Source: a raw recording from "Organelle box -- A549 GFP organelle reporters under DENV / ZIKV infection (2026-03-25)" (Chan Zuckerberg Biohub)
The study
Live A549 human lung adenocarcinoma cells, each well carrying one GFP-tagged organelle marker, were imaged in 3D every 6 h on a spinning-disk confocal, in two uninfected wells, a Dengue-virus well and a Zika-virus well. The collection lets organelle markers and cell appearance be compared across these conditions.

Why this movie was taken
It is one of 9 fields filmed with this marker in Dengue well C4; it was not chosen for what it shows and may be uneventful. Left: GFP-tagged SLC3A2, a plasma membrane marker, as the archive's maximum projection, which may not span the full cell depth (gamma 0.7; brightest parts can saturate). Right: label-free phase reconstructed from brightfield, one plane. Four frames at 0, 6, 12 and 18 h after the first frame; filming began a few hours after virus was added, dose not given. Scale 0.353 µm per pixel. No channel reports which cells are infected. Cells can move, divide or detach unseen between frames. Bleaching, drift and focus are uncorrected. Fields of one well may overlap and are not independent replicates.

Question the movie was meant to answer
Do the SLC3A2-GFP signal, cell shape, cell number or phase texture change over 18 h in the Dengue well, and does any change differ from the uninfected and Zika wells?

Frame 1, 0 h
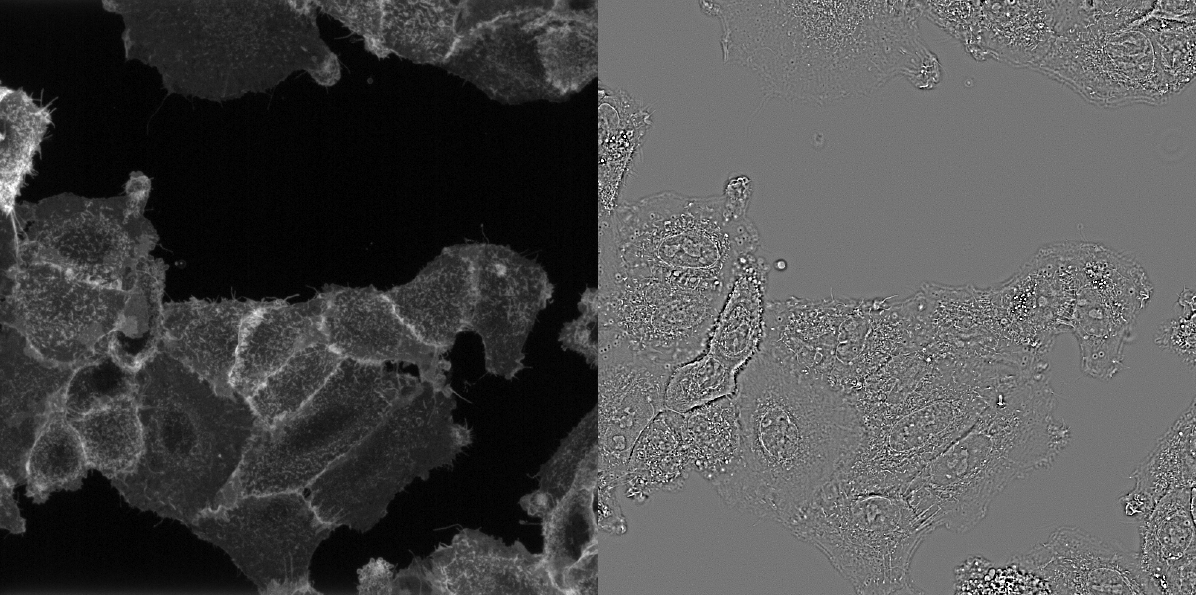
These A549 cells are epithelial-like lung carcinoma cells, growing here as islands that cover a little over half of the field, with open space to spread into. SLC3A2 (CD98 heavy chain) is a single-pass glycoprotein that carries amino-acid transporters such as LAT1 to the cell surface and also binds β1 integrin [PMC10562705], so its GFP tag outlines the plasma membrane. From other work, Dengue virus enters by endocytosis and replicates on remodelled ER [PMC11721386]. Any effect on this marker would therefore probably be indirect, through altered trafficking, protein synthesis, adhesion or cell death.

At this first time point, a few hours after virus addition, most cells are well spread and attached. SLC3A2 marks short streaks across their upper surfaces, probably microvilli or small folds, and fine filopodia or retraction fibres at free edges. Cell contacts look brighter, at least partly because two membranes meet there and the projection stacks their height. Some broad, flat cells are dimmer with fewer streaks, suggesting uneven expression or less folded membrane. Between the upper-left cells and the island, two narrow cells stand taller than their neighbours: phase gives them sharp edges, and SLC3A2 has dark patches over them, probably because their tops rise out of the projection. They may be recent daughters or partly retracted cells. A densely granular cell at the lower border may be stressed; similar cells occur in uninfected wells. None of this identifies infected cells.

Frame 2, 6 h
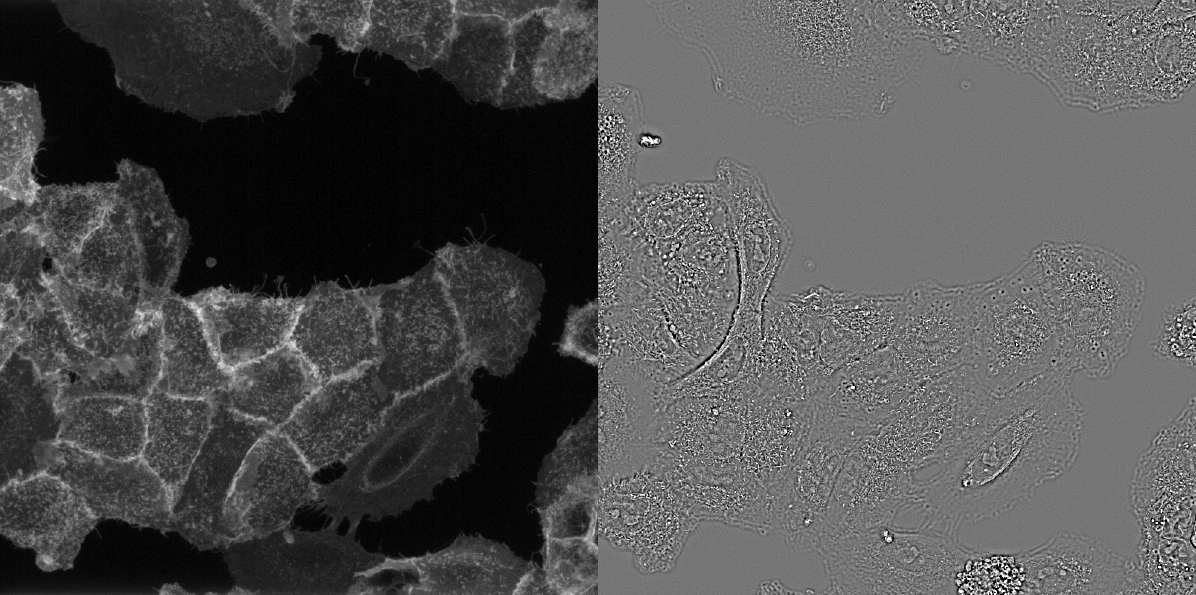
The island has repacked while also spreading. Where a broad, dim cell bordered several small cells at 0 h, polygonal cells now meet along straighter SLC3A2-marked contacts, with one dim cell in a narrow wedge. At the right end, the deep notch beneath the tip has largely closed as cells there broadened and met. Cells cover about 65% of the field, up from 58%, so tighter contacts formed without overall shrinkage. Crawling and renewed cell-cell adhesion probably drive this. More cells seem to occupy the mid-island, but division and migration between frames cannot be told apart, and I cannot match every cell.

Free edges are remodelling too: at the upper left a spindle-shaped cell with a broad lamella now lies where a knobbed projection stood, perhaps one of the tall pair seen at 0 h, and the large, dim upper cell has lost its bulbous tail. Fine strands span a new gap at the lower margin, probably retraction fibres left as cells pulled apart. In a dim cell beside it, SLC3A2 outlines an oval around the nuclear region, perhaps membrane draped over a raised nucleus or some intracellular marker.

SLC3A2 remains at surfaces and contacts, and the granular cell at the lower border persists. There is no clear sign of widespread cell death, and nothing here is specific to Dengue.

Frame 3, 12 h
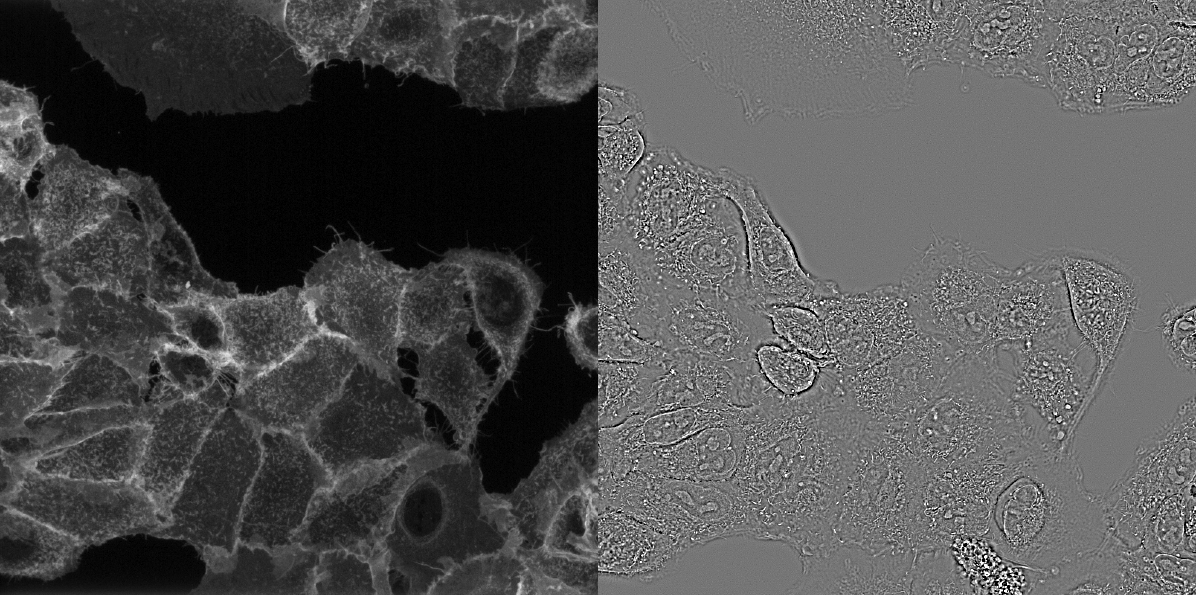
The island keeps remodelling, closing some gaps while opening others; cell cover rises again, to about 72% of the field. Cells at its lower right have spread to fill the gaps seen at 6 h and now touch the neighbouring cells, whereas the right tip has loosened. There, cells bridged by fine SLC3A2-marked strands surround new openings, and one cell has drawn up into a thick teardrop with a tail. Uneven contractile pulling and crawling would explain both, so contacts are being made and lost locally while the sheet as a whole expands.

Two small, thick-edged cells now sit side by side mid-island with strands to their neighbours. They may be daughters of a recent division still respreading, though retraction or stress is possible and no mitosis was caught. Uninfected wells contain similar tall cells tethered by strands, one of them dividing, so the form needs no virus.

What is probably the same dim cell now has a rounder oval, and phase shows a sharp border around its nuclear region. Inside the oval SLC3A2 falls to about a third of its level over the flat part of the cell, and the thick pair is dark in the middle too. A nucleus that excludes the marker would not alone darken a cell below its thin margin, because membrane still covers it. The simplest reading is a raised dome whose top lies outside the projection, though perinuclear marker could add to the ring.

Surface labelling and the granular cell persist, without widespread death or a Dengue-specific change.

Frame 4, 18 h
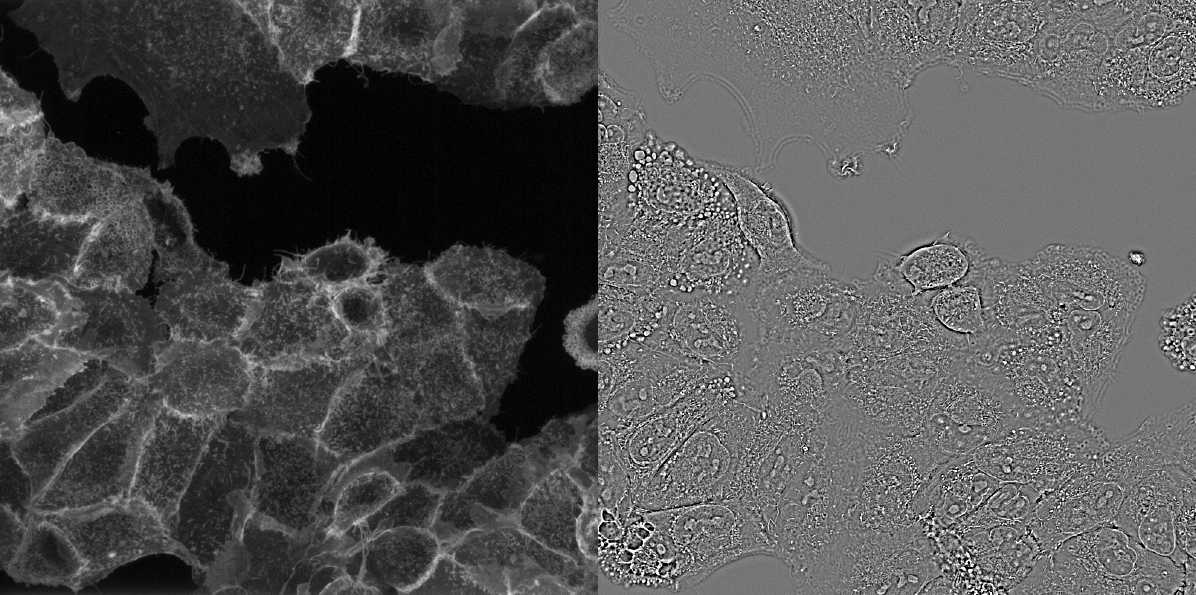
Surface membrane has changed in a few cells while the island has resealed. In two upper-left cells the short SLC3A2 streaks have largely given way to small rings, and phase shows many more round bodies there, the largest about 5 µm across. SLC3A2 is enriched where those bodies lie, and some bulge from the free edge. They are therefore probably membrane-lined blebs or plasma-membrane-derived vacuoles rather than lipid droplets. A lower-left cell holds larger, angular compartments without a matching SLC3A2 outline, more like internal vacuoles. Uninfected cells in another well carry the same SLC3A2-lined bodies, so these rounded bodies are no sign of Dengue by themselves. The separate right-hand cell is coarsely granular, as it was at 0 and 6 h.

The right tip is continuous again: the strand-bridged openings are gone, no teardrop-shaped cell remains, and SLC3A2-marked cells meet in a sheet with a broad lamella, probably through crawling and renewed adhesion. The lower-right cells have also closed in, and cells cover about 78% of the field. Parts of the large dim cell above have advanced some 20 µm toward the island, with concave arcs between them that suggest tension between adhesion points.

Flat cells occupy the site of the earlier thick pair, while a similar pair sits at the upper margin. The first pair may have respread or migrated; a new division is also possible. The dim cell's oval is no longer recognizable. Surface SLC3A2 persists without widespread death.

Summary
A549 cells behave as a motile epithelium: they hold neighbours through adhesions, crawl with lamellae at free edges, and carry the amino-acid transporter partner and integrin-binding protein SLC3A2 over their surfaces. At 0 h, spread cells formed loose islands, with SLC3A2 on short surface streaks, fine edge protrusions and contacts, and a tall pair stood at the upper left. By 6 h the central island had packed into polygonal cells and the notch under its right tip had narrowed, while a strand-bridged gap opened at its lower margin. By 12 h that region had largely filled, but the right tip had loosened around a teardrop-shaped cell, and a thick pair stood mid-island. By 18 h the tip was continuous again, the lower-right cells had joined the island, and a thick pair lay at its upper margin. Cell cover rose steadily, from 58 to 65, 72 and 78% of the field. Crawling, contractile pulling and re-adhesion probably drove these changes, with division likely adding cells. By 18 h a few cells carried coarse rounded bodies, in two of them lined by SLC3A2, but most cells stayed attached with SLC3A2 at their surfaces.

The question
This movie answers partly. SLC3A2 keeps its surface and contact pattern in most cells; its mean level over covered area, with the display gamma undone, rose about 14%, within the −1 to +13% of three uninfected fields or close to it, and focus and crowding limit that measure. Cell shape changes clearly, and occupied area rises; cells were not counted. Phase texture coarsens in a subset of cells, most clearly at 18 h. Widespread death is absent, which does not exclude infection: in A549 cells, Dengue-induced death became prominent only at 48 h in one study [PMC3817122].

The other wells give no clear Dengue-specific change. Coarse bodies, tall dark-centred cells and strand-bridged gaps also occur in uninfected fields. One difference is worth pursuing: cover grew by 35% here and 28% in a second Dengue field, against 48 to 62% in three uninfected fields. With one Dengue well and two fields this may reflect local cell arrangement. The one Zika field examined started at 79% cover and became confluent, so its growth cannot be compared, and infected cells are unmarked.

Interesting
1. In two upper-left cells, SLC3A2 streaks become rings between 6 and 18 h, partly visible at 12 h, as round bodies accumulate in phase. The SLC3A2 lining favours surface blebs or plasma-membrane-derived vacuoles over lipid droplets; moderate confidence. Uninfected cells show them too, so stress or cell state may be enough. A lower-left cell's angular vacuoles lack that lining and may be different. A membrane-impermeant dye, lysosome and lipid dyes and Dengue E staining, scored against controls, would test this.

2. Thick adjacent pairs stand at 0, 12 and 18 h, with SLC3A2-poor centres. They are plausibly daughters respreading after division, their tops perhaps outside the projection; moderate confidence. An uninfected field shows a dividing cell of similar look. Imaging every 10 min with a DNA marker and the full z-stack would tell.

3. A dim cell shows an SLC3A2 oval at 6 and 12 h that is unrecognizable at 18 h. At 12 h its inside is about three times dimmer than the flat margin, which favours a raised dome cut off by the projection; perinuclear marker may contribute. Confidence is moderate. Full z-sections and surface-only antibody staining would separate these.

